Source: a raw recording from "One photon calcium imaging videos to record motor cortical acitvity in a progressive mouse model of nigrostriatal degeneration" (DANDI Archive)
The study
The authors image primary motor cortex (M1) repeatedly, at several ages, in freely moving MitoPark mice, a model of progressive nigrostriatal dopamine neuron loss, and in control mice during a reach-to-grasp task.

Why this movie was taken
It is one of many recordings in this longitudinal collection, not chosen for its content, and may be uneventful. MitoPark mouse ncb1895, 18-week age point; reach times are not given. Virally delivered CaMKII-GCaMP6f (brighter when calcium rises as a neuron fires) labels excitatory neurons, listed as layer 5 intratelencephalic cells, viewed from the side through a prism GRIN lens with a head-mounted one-photon microscope. Left panel: fluorescence with out-of-focus glow, fixed contrast; any blood vessels look dark. Right panel: same field, local dF/F minus its 25 px blur (removing field-wide changes), zeroed at each pixel's 25th percentile, shown from -0.4% to +4.4%; active neurons flash bright, but vessel edges can also show with motion or width changes. Recorded at 20 Hz, 7 raw frames averaged per movie frame (about 0.35 s); 171 frames, 0 to 59.45 s, an excerpt of a longer session. No motion or bleaching correction was applied here. Scale not recorded; orientation may be rotated or mirrored.

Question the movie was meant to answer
Which M1 neurons are active, when and where, in this mouse at this age, for comparison with other ages and with controls?

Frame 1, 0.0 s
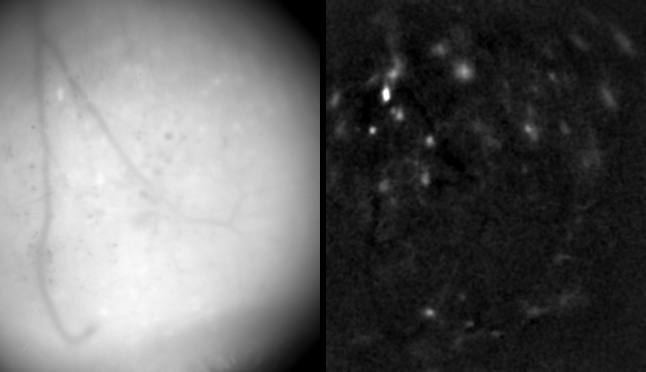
Excitatory neurons of primary motor cortex, listed as layer 5 intratelencephalic cells, are being filmed as they fire. These cells send axons to other cortical areas and to striatum, so they link motor cortex with the circuit that midbrain dopamine normally tunes. Spikes open voltage-gated calcium channels, calcium binds GCaMP6f, and the cell brightens within a fraction of a second, then fades more slowly as calcium is cleared. In MitoPark mice, mitochondrial failure progressively kills dopamine neurons; by 18 weeks, other work leads one to expect substantial loss. The recording asks which cortical cells are active and when, although no reach times tell us what the animal is doing.

At this moment activity is sparse. About a dozen compact, soma-sized spots stand above their own baselines, most of them near the forked blood vessel, and one cell between its branches far outshines the rest. Another active cell lies near the vessel's hooked end, while most of the tissue between is quiet. The hazy streak by the fork could be a neurite or vessel movement, and broader spots are probably deeper, out-of-focus cells. A single frame cannot say whether these calcium signals are rising or decaying, nor whether dopamine loss shaped the pattern.

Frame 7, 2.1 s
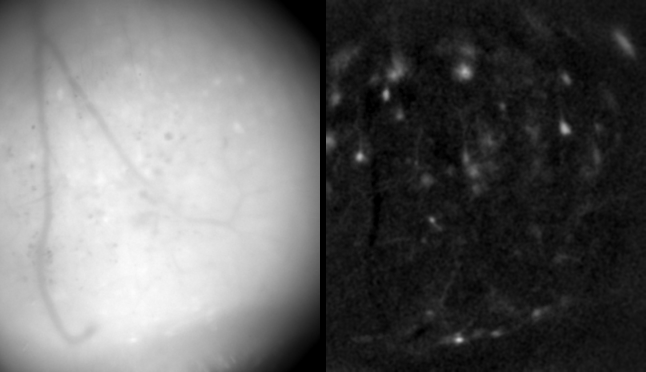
The active set of neurons is turning over within two seconds. The brightest cell, between the vessel branches, dims steadily, and several smaller neighbours fall toward baseline, so the first frame caught those signals decaying. Calcium is probably being pumped out as they stop or slow their firing. The broad spot beyond the fork instead climbs until about 1 s, then declines slowly, still at roughly two thirds of its peak at 2.1 s, so its firing probably peaked near 1 s and eased off.

Other cells join at different times. A neuron beside the long vessel branch rises abruptly between 1.0 and 1.4 s. Another, farther across the field, fires briefly near 0.5 s, dips, and is strongest at 2.1 s. Both have a tapered soma, and the first sends a thin process toward the fork, probably the apical dendrite of a pyramidal cell seen side-on. A row of spots beyond the vessel's hooked end also brightens by about 1 s; these may be neurons, but movement along that tissue border could contribute. Darkening along the vessel suggests it shifts or widens.

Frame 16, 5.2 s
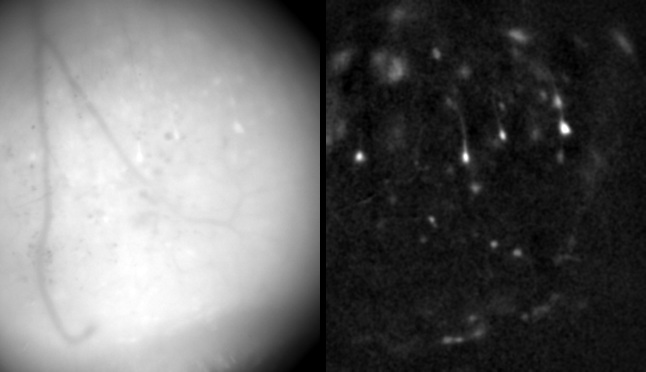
Pyramidal neurons are taking turns firing, and some now light up along their apical dendrites. A cell beside the slanting vessel branch is only weakly lit through 3.5 s, with a faint trace of its dendrite, then climbs from 3.8 s to the display ceiling by about 4.9 s. Its soma and a long, thin dendrite brighten together, and the soma also shows in raw fluorescence, so this is firing rather than vessel movement. Back-propagating spikes probably open calcium channels along the dendrite, though dendritic spikes could contribute, and 0.35 s sampling cannot show which compartment leads. The visible dendrites run roughly parallel, probably toward the pia.

Other cells fire repeatedly. The neuron beside the long vessel branch fades, then reignites by 4.9 s. A cell farther across peaks near 3.5 s, dims and recovers. The far tapered cell brightens strongly by about 3 s, and a neighbour with a curved process joins by 4.9 s. Two small spots deeper in the field brighten together around 3.5 s and again at 5.2 s, hinting at shared input.

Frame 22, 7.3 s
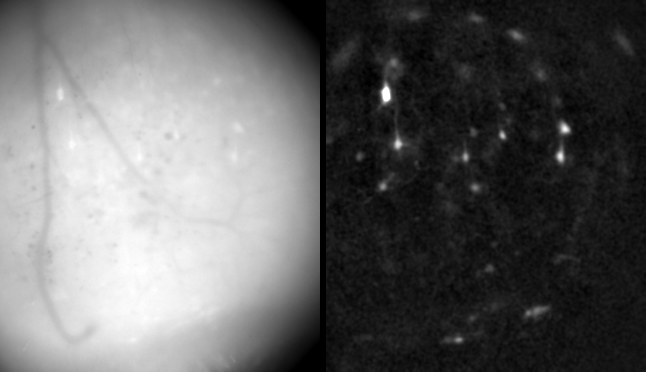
Firing has shifted to pyramidal neurons between the vessel branches, while the group beside the slanting branch winds down. Near the fork, the neuron that led at the start fires again: it appears faintly at 5.6 s, becomes one of the brightest cells within a second and is still brightening in raw fluorescence at 7.3 s. This gradual rise suggests calcium accumulating over a sustained spike train rather than one brief burst. Two deeper neighbours follow: one appears by 7.0 s, and the other jumps between 7.0 and 7.3 s, lighting its soma, apical dendrite and probably short basal dendrites. The sequence could reflect shared input, but does not show that one cell drives the next.

The cell beside the slanting branch decays over two seconds. By 7.3 s its dendrite keeps only about a quarter of its peak signal while its soma keeps more than half, so the dendrite's faster loss is not just weaker signal fading from view. In other layer 5 cells too, calcium signals decay more slowly in the soma than in dendrites (PMC6974354). The two small deep spots fade together, keeping the hint of shared input. Across the field, the far tapered cell stays active as the cell just below it brightens in steps, with a jump at 7.3 s.

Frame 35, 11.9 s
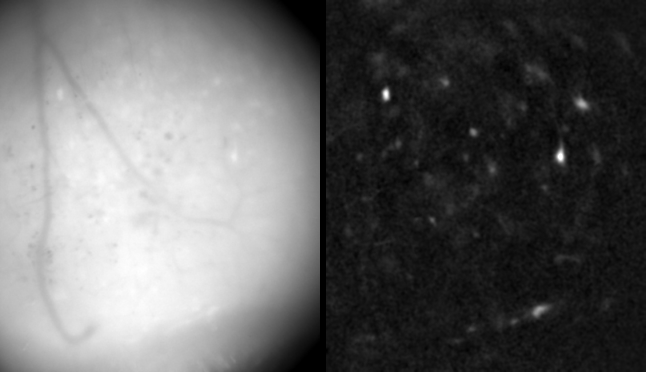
Most of the pyramidal neurons active at 7.3 s fall quiet, but they do so at different rates, and two keep firing. The deeper cell between the vessel branches peaks near 8.0 s with its dendrite lit, then is weak by 11.9 s. Its dendrite again disappears before its soma. The bright cell nearer the fork saturates the change display past 10 s, but its raw fluorescence peaks near 8.7 s and takes about 2.5 s to fall by half. Brief responses in this field typically halve in about one second, so its spiking probably slowed from 8.7 s rather than stopping at once.

Other cells take brief turns. One outside the long vessel branch is bright at 8.0-8.7 s, and another beyond the slanting branch rises by 8.7 s, peaks at 9.4-9.8 s and declines. One of the two small deep spots fires alone at 9.4-9.8 s, so any input they share does not always drive both. The far pair, active together earlier, separates: the upper tapered cell falls nearly silent, while the lower dips, then reignites by 9.4 s and is bright at 11.9 s. A further neighbour joins at 11.9 s.

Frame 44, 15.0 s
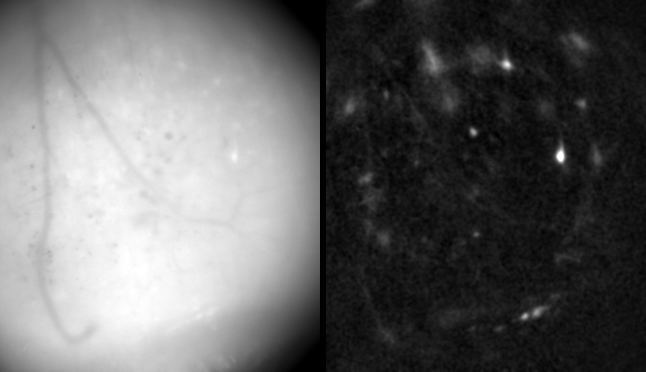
One pyramidal neuron keeps firing while its neighbours turn over. The lower cell of the far pair stays near the display ceiling throughout and shows in raw fluorescence. Such persistence implies repeated spiking, not slow decay from one burst. Its raw signal swells near 12.9 s, sags by 13.6 s and swells again at 14.3 s, and its long apical dendrite follows: clear at 12.2-12.9 s, lost beyond the soma's tip by 13.6-14.0 s, visible again at 14.3 s. Dendritic calcium thus rises and falls with the soma, as successive groups of back-propagating spikes would produce.

Meanwhile, the cell near the fork decays to near baseline, and the neighbour that joined at 11.9 s fades after about 13 s. A small cell mid-field brightens by 13.3 s, peaks near 13.6 s with a thin dendrite, then declines. Another, weak from 13.3 s, jumps between 14.7 and 15.0 s.

Broad patches beyond the fork also strengthen from 14.0 s, perhaps from out-of-focus cells recruited together. The long vessel's edges appear at the same time, however, so tissue movement or a change in vessel width may contribute; patches along it are especially uncertain.

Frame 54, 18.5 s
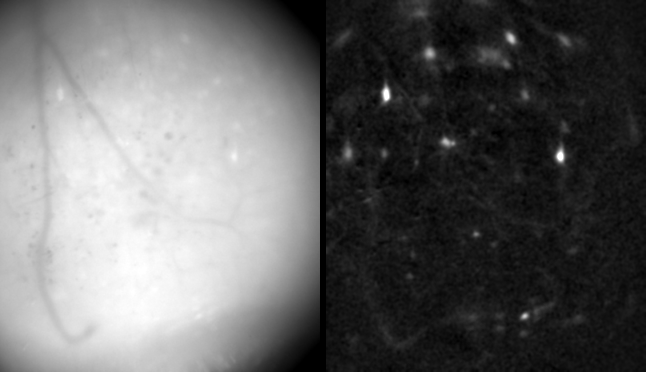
A new group of pyramidal neurons switches on while one cell holds its firing. The lower cell of the far pair, bright since 9.8 s, stays intense to 18.5 s, so its spiking has probably continued for over eight seconds. Its apical dendrite shows again near 16.1 s. Its upper partner reactivates at 16.8 s and then fades, so the two overlap again without matching in duration.

After 17 s, recruitment is staggered. Two cells beyond the slanting branch appear by 17.5 s and are fading by 18.5 s. The cell between the branches near the fork emerges at 17.8 s and becomes intense, also in raw fluorescence, by 18.5 s. A close-set pair mid-field and a cell outside the long vessel then brighten, while the earlier mid-field neuron decays. Clustered onsets could reflect shared input, perhaps linked to movement.

The broad patches beyond the fork wane while vessel edges come and go, which favours deep-cell activity there over motion.

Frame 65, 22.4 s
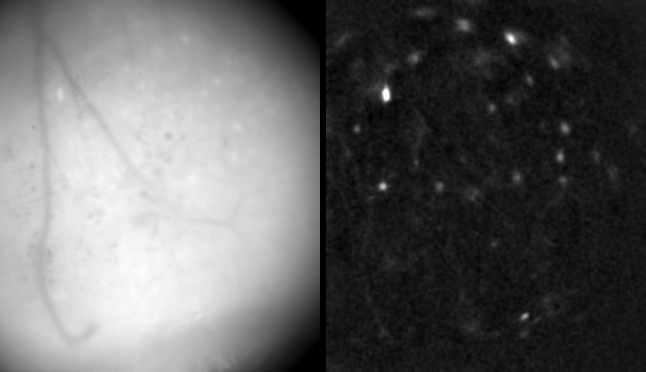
The longest-firing pyramidal neuron winds down as others take over. The lower cell of the far pair, active since 9.4 s, stays intense to about 20 s and has lost more than half its signal by 22.4 s. Its upper partner flares by 19.2 s, with its apical dendrite lit to 19.9 s, and both then dim together over two seconds. Their onsets differed but their declines match, perhaps because a common drive was withdrawn. The cell near the fork remains intense throughout, also in raw fluorescence, so it has probably kept spiking. A neuron near the field's edge beyond the slanting branch joins this sustained group: it climbs to the display ceiling by 19.6 s, peaks near 20.5 s and is still bright at 22.4 s.

Recruitment elsewhere is staggered. The close-set pair fades by about 20 s, while two cells beyond the slanting branch build up, are strongest around 20.3-21.0 s and decline. Between the branches, a deeper neuron appears at 21.0 s with a thin process; by 22.4 s it has faded and an adjacent cell, the one that fired briefly at 7.0 s, is brighter. Steady neighbours argue that these are two cells, not tissue drift. Weaker cells also appear at that depth by 22.4 s, while the broad patch beyond the fork nearly disappears.

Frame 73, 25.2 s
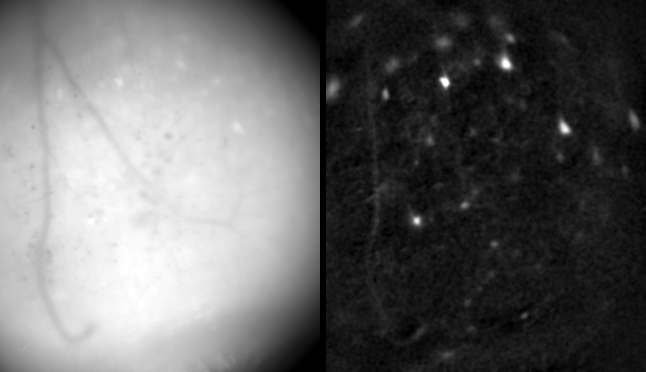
Pyramidal neurons are handing over activity again, mostly to cells beyond the slanting branch. The neuron near the fork, intense since about 18 s, dims progressively and has fallen to about half by 25.2 s, so its firing has probably slowed or stopped. Between the branches, the deep cell bright at 22.4 s fades, while a still deeper neuron is clear by 23.4 s and strengthens until 24.8 s, with a short apical process.

A close-set pair and a mid-field cell respond briefly around 23.4-24.1 s. Then one neuron just beyond the slanting branch starts at 24.1 s and is at the display ceiling by 24.8 s, and a second, farther out, follows about one frame later. Onsets this close could reflect shared input. The upper far-pair cell reignites by 23.1 s while its lower partner wanes, weakening the idea of one common drive, and it surges once more at 25.2 s.

Vessel edges show at 25.2 s, suggesting slight motion or width change, but the brightest somata also stand out in raw fluorescence.

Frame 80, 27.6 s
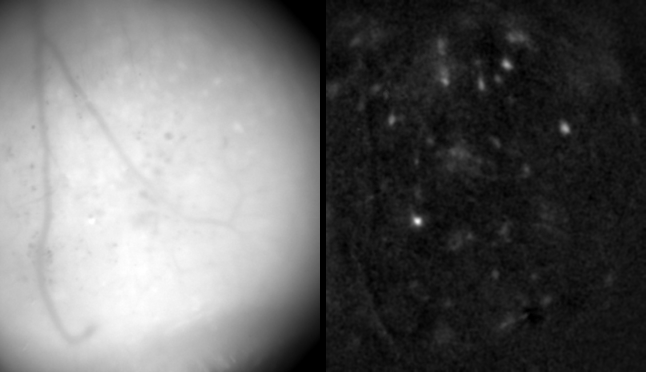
Most of the intensely active pyramidal neurons are winding down, while the deep cell between the vessel branches starts a second bout. That cell dips by 25.9 s, is bright again by 26.6 s and holds to 27.6 s, so renewed spiking probably reloaded it with calcium. Beyond the slanting branch, one of the two cells that switched on together fades from about 25.9 s, but the other stays intense to about 26.6 s. Their shared onset therefore did not set a shared duration. The upper far-pair cell climbs through its renewed flare to about 25.9 s and dims only from about 26.6 s.

Brief responses fill in. A neuron beside the slanting branch peaks near 25.9 s and fades, another farther across is clearest at 26.6 s, and a cell beyond the branch lights its soma and apical dendrite from 26.9 s, strongest at 27.3 s. A neuron between the branches near the fork emerges by 27.3 s. The broad glow at the slanting branch at 27.6 s could be out-of-focus cells, neuropil or a vessel change.

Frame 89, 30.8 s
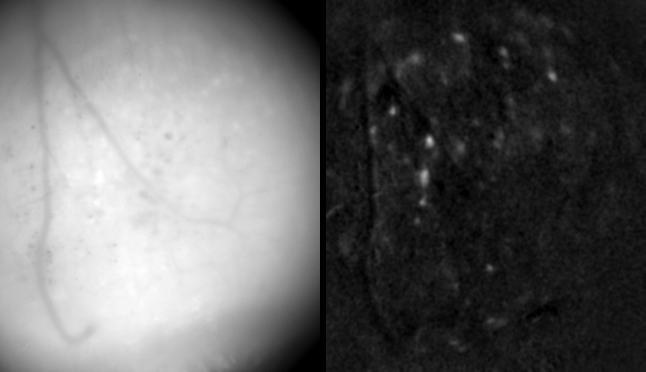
Activity drops to a weaker, scattered state, then a group of pyramidal neurons between the vessel branches switches on together. The deep cell there ends its second bout: it stays bright to 28.0 s, dims from 28.7 s and is barely visible by 30.8 s, so its firing has probably slowed or stopped. The intense neuron farther across fades on a similar schedule. Brief responses overlap these declines: a cell at the slanting branch is clear from 28.7 to 29.4 s, and a mid-field neighbour at 29.7-30.1 s.

Between 30.1 and 30.8 s, several somata brighten in a rough line from near the fork toward the deep cell. The strongest also shows in raw fluorescence, supporting real firing. Shared input could produce this near-simultaneous onset, although one member is already faint at 30.1 s. Vessel edges are marked around 29.4 s, so tissue probably shifts slightly, and spots near the vessel's hooked end are uncertain. The deep cell's stable position argues against drift creating the new group.

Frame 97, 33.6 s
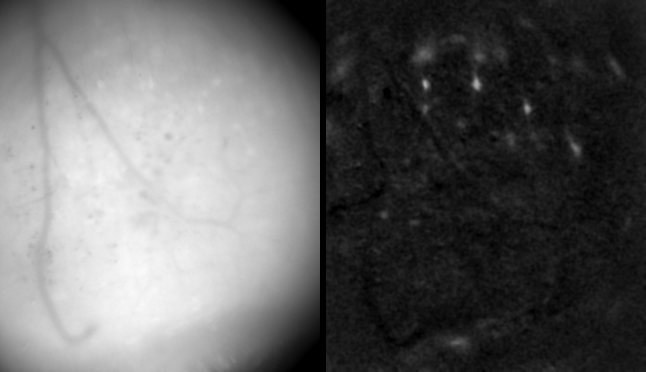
The group of pyramidal neurons between the vessel branches proves short-lived, and firing moves beyond the slanting branch. Its two strongest members stay bright to 31.1 s, then dim together by 31.8 s and are nearly gone by 33.2 s. Their similar time course strengthens the case for brief shared input, unlike the long, independent bouts seen earlier.

Other cells replace them in turn. By 31.8 s a neuron just beyond the slanting branch is intense, fading by 33.2 s, while two deep cells near the long vessel appear and the stronger peaks around 32.2 s. Farther across, a cell builds to a peak near 32.9 s with its apical dendrite lit and remains bright. By 33.2 s a tapered cell beside the far pair, but distinct from both its members, and one near the slanting branch switch on, and a neighbour strengthens by 33.6 s.

The long vessel's edge flashes at 32.5 s, so slight movement or width change is likely, but it cannot explain these compact somata with dendrites. Broad glow beyond the fork returns, probably from out-of-focus cells.

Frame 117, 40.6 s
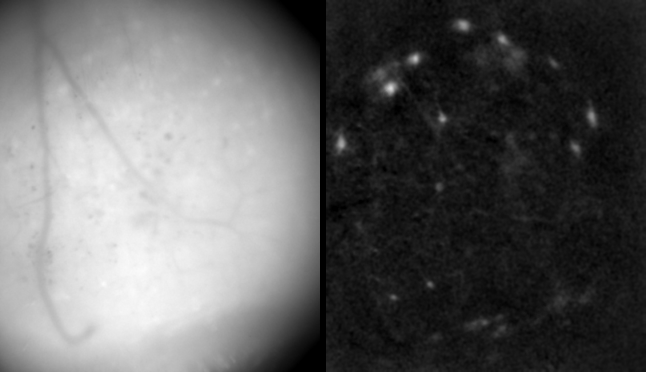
Pyramidal neurons around the fork and slanting branch take over as the cells active at 33.6 s wind down. The two strongest beyond the slanting branch weaken by 34.6 s and are nearly gone by 37.1 s. A tapered cell across the field instead fires in repeated bouts: it brightens again at 34.6 s, sags by 35.7 s, peaks at 37.4 s and flares once more at 38.5 s, then dims by 40.6 s, after a neighbour above it has switched on.

Just beyond the slanting branch near the fork, a neuron rises by 37.1 s, becomes the brightest cell by 38.1 s and then declines. A cell between the branches emerges by 39.5 s and strengthens by 40.6 s, also in raw fluorescence. It lies beside the fork cell of the first half-minute, not on it, so it is a second neuron. This looks like a handover, perhaps from shifting input, but does not show one driving the other.

By 40.6 s, a cell outside the long vessel and another beyond the slanting branch join. Near the long vessel's lower end, one small cell peaks at 39.5 s and a neighbour is clear only at 40.6 s, another staggered turn. Broad patches probably reflect out-of-focus cells; spots along the tissue border remain uncertain.

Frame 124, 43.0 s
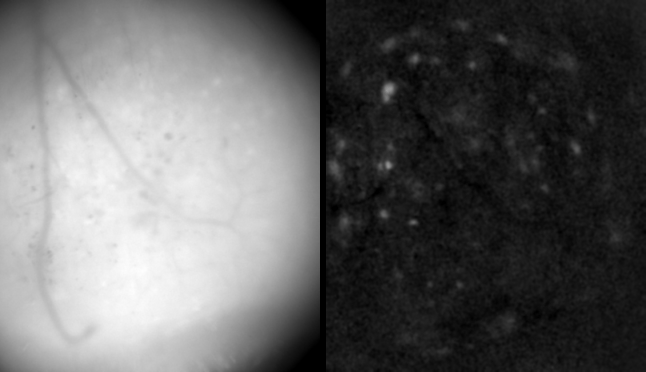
Strong firing gives way to weaker, more scattered activity as most of the bright pyramidal neurons wind down. The cell between the branches near the fork holds until about 41.3 s, then dims gradually but remains the brightest at 43.0 s. A lobe beside it by then may be a second cell. The neuron outside the long vessel also declines, while one beyond the slanting branch fades within 0.7 s, consistent with a briefer response.

Across the field, the upper tapered cell dims after 41.3 s as the lower one peaks near 42.0 s, another staggered turn. Two small mid-field cells become clear together around 41.3 s and fade by 42.7 s, perhaps through brief shared input.

From 42.0 to 43.0 s, several small spots appear one after another between the branches, beside the long vessel. They may be neurons starting to fire, but that vessel's edge shows at 42.0-42.3 s and the slanting branch darkens at 43.0 s. Tissue movement or vessel widening could therefore contribute, especially to the faintest spots.

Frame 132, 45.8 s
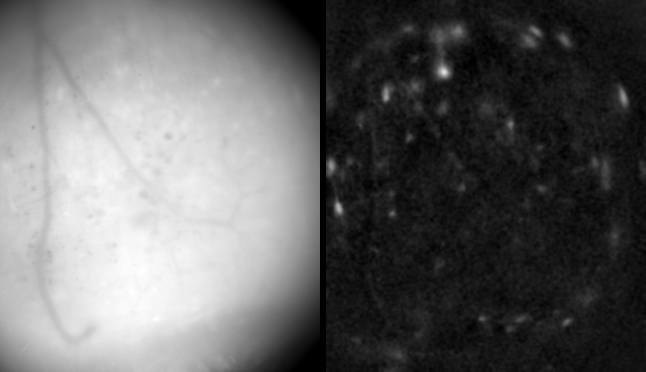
Pyramidal neurons switch from weak, scattered activity back to strong firing, in two overlapping turns. Near the fork, between the vessel branches, the cell bright at 40.6 s keeps fading while the close neighbour that had appeared as its lower lobe takes over, climbing from 43.0 s to a peak near 44.4 s. This second soma lies at or overlapping the place of the fork cell that fired in long bouts earlier, so that neuron has probably resumed spiking after a long silence. A deeper tapered cell joins at 44.4 s, peaks by 44.8 s with a short apical process, and is faint by 45.8 s, suggesting a brief burst.

As these wane, a neuron beyond the slanting branch becomes the brightest cell. Glow along its apical side strengthens before its soma stands out at 45.5 s; dendritic input could do this, but so could overlapping out-of-focus cells. Outside the long vessel, one cell fades while another, with a thin process, builds. A tapered cell across the field stays active from 44.4 s.

The small spots between the branches fade by 44.1 s. Spots along the hooked-end border appear with the long vessel's edge at 45.5 s, so tissue movement may explain them.

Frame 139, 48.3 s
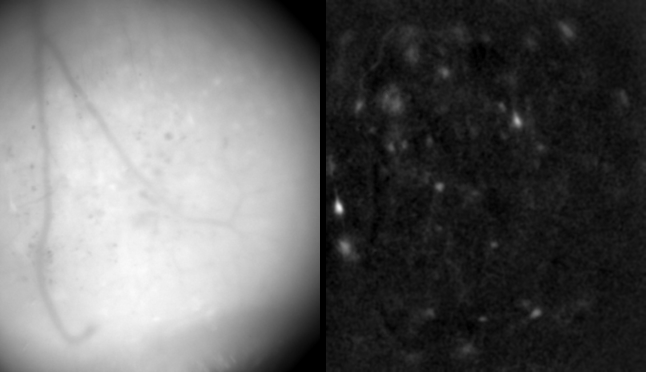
Firing passes from the neuron beyond the slanting branch to cells outside the long vessel and mid-field. The first neuron stays bright to 46.5 s with its apical side lit, then decays over about two seconds, as calcium is probably cleared after spiking slows. The tapered cell outside the long vessel dips by 47.6 s and re-intensifies by 48.3 s, suggesting renewed spiking, and a neighbour joins it by 47.6 s. Mid-field, a cell appears at 47.9 s and is intense at 48.3 s with a thin dendrite. It lies slightly off a cell active earlier, so it is probably a close neighbour.

Between the branches, small somata take turns. A broad glow near the fork grows from 47.6 s, probably a deeper cell or neuropil.

The long vessel's edge brightens from 46.2 to 46.9 s, then both vessels darken, indicating tissue movement or a width change. The patch beside that vessel at 46.9 s and the fading spots around the field's rim may therefore not be firing.

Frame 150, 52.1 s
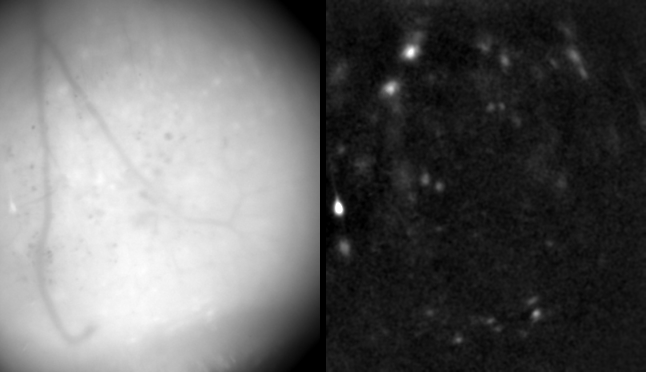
Sustained firing outside the long vessel continues while two pyramidal neurons near the fork become strongly active. The tapered cell outside that vessel stays near the display ceiling, also in raw fluorescence, where it is still climbing, and its thin apical process is clear at 52.1 s, so it has probably kept spiking. Its neighbour gradually dims from about 49.3 s.

A neuron just beyond the slanting branch brightens by 49.0 s, with glow on its apical side, sags near 51 s and climbs again by 52.1 s. It lies close to, but not on, the cell that peaked there at 38 s. Between the branches, a soma emerges by 51.4 s beside the earlier broad glow. Its position matches the cell bright at 40.6 s, so this is that neuron firing strongly again, and the glow below it is probably a separate source.

The mid-field neuron winds down from 49.0 s. Far across the field, one cell peaks near 49.7 s and fades as another elongated cell lights by 51.4 s. Deeper between the branches, a partner joins an already active cell by 50.4 s; both persist, so any shared input began unequally. Vessel edges at 49.0 s leave nearby faint spots uncertain.

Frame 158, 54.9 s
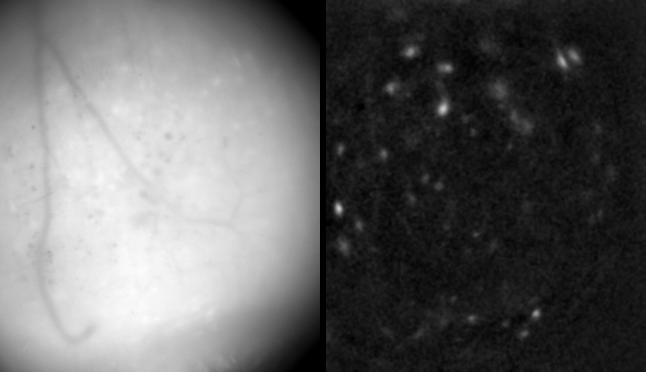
Firing passes from the two neurons near the fork to a pair of pyramidal cells beyond the slanting branch. Both fork cells dim gradually from about 53 s, so their spiking has probably slowed. Beyond the branch, one cell appears by 53.5 s and soon looks double-lobed, perhaps two touching somata. A deeper neighbour, faint at 53.5 s, is bright by 54.6 s, with a short process extending past its soma that is probably its apical dendrite.

The tapered cell outside the long vessel also starts to dim, while a cell above it responds briefly, peaking near 53.2-53.5 s. A close-set mid-field pair brightens and fades together by about 54.6 s, and the deep pair between the branches also declines together; both fit shared input. Across the field, the elongated cell intensifies to about 53.9 s, then a parallel partner stands beside it.

Thin vessel-like lines around 53.9 s suggest slight tissue movement, leaving faint spots beside the long vessel uncertain. Broad patches beyond the slanting branch are probably deeper cells.

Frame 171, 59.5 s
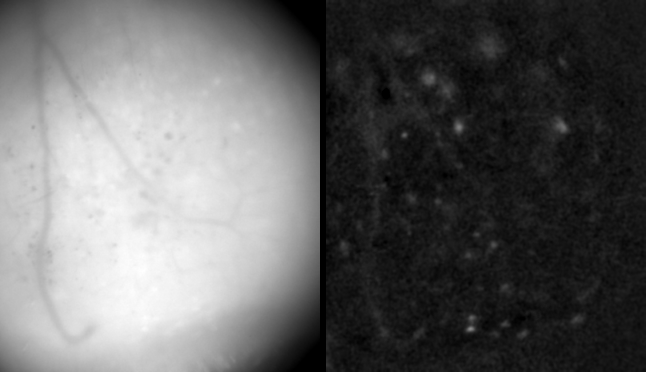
Most of the strongly active pyramidal neurons wind down, and the excerpt closes in a weaker, scattered state. The clearest new event is a small soma between the branches: silent at 55.6 s, it is intense by 56.3 s, also in raw fluorescence, with a faint process above it. It peaks near 56.7 s, then loses half its signal in a little over a second and is faint by 59.5 s. That decay is typical of brief responses in this field, so one strong burst followed by calcium clearance explains it without continued spiking. A cell beyond the slanting branch flashes at the same moment, peaking at 56.0 s and fading within a second.

Elsewhere, the elongated far pair, the cells beyond the slanting branch and the tapered cell outside the long vessel fade. A deeper neuron between the branches peaks near 57.0 s. A far tapered cell, the upper member of the earlier far pair, lights by 58.1 s with its apical process, and a cell beyond the slanting branch emerges by 58.8 s.

Vessel outlines strengthen, so movement or width change leaves the border spots and the glow near the fork uncertain. Across the minute, staggered turns dominate, but without reach times or a control they cannot be attributed to dopamine loss.

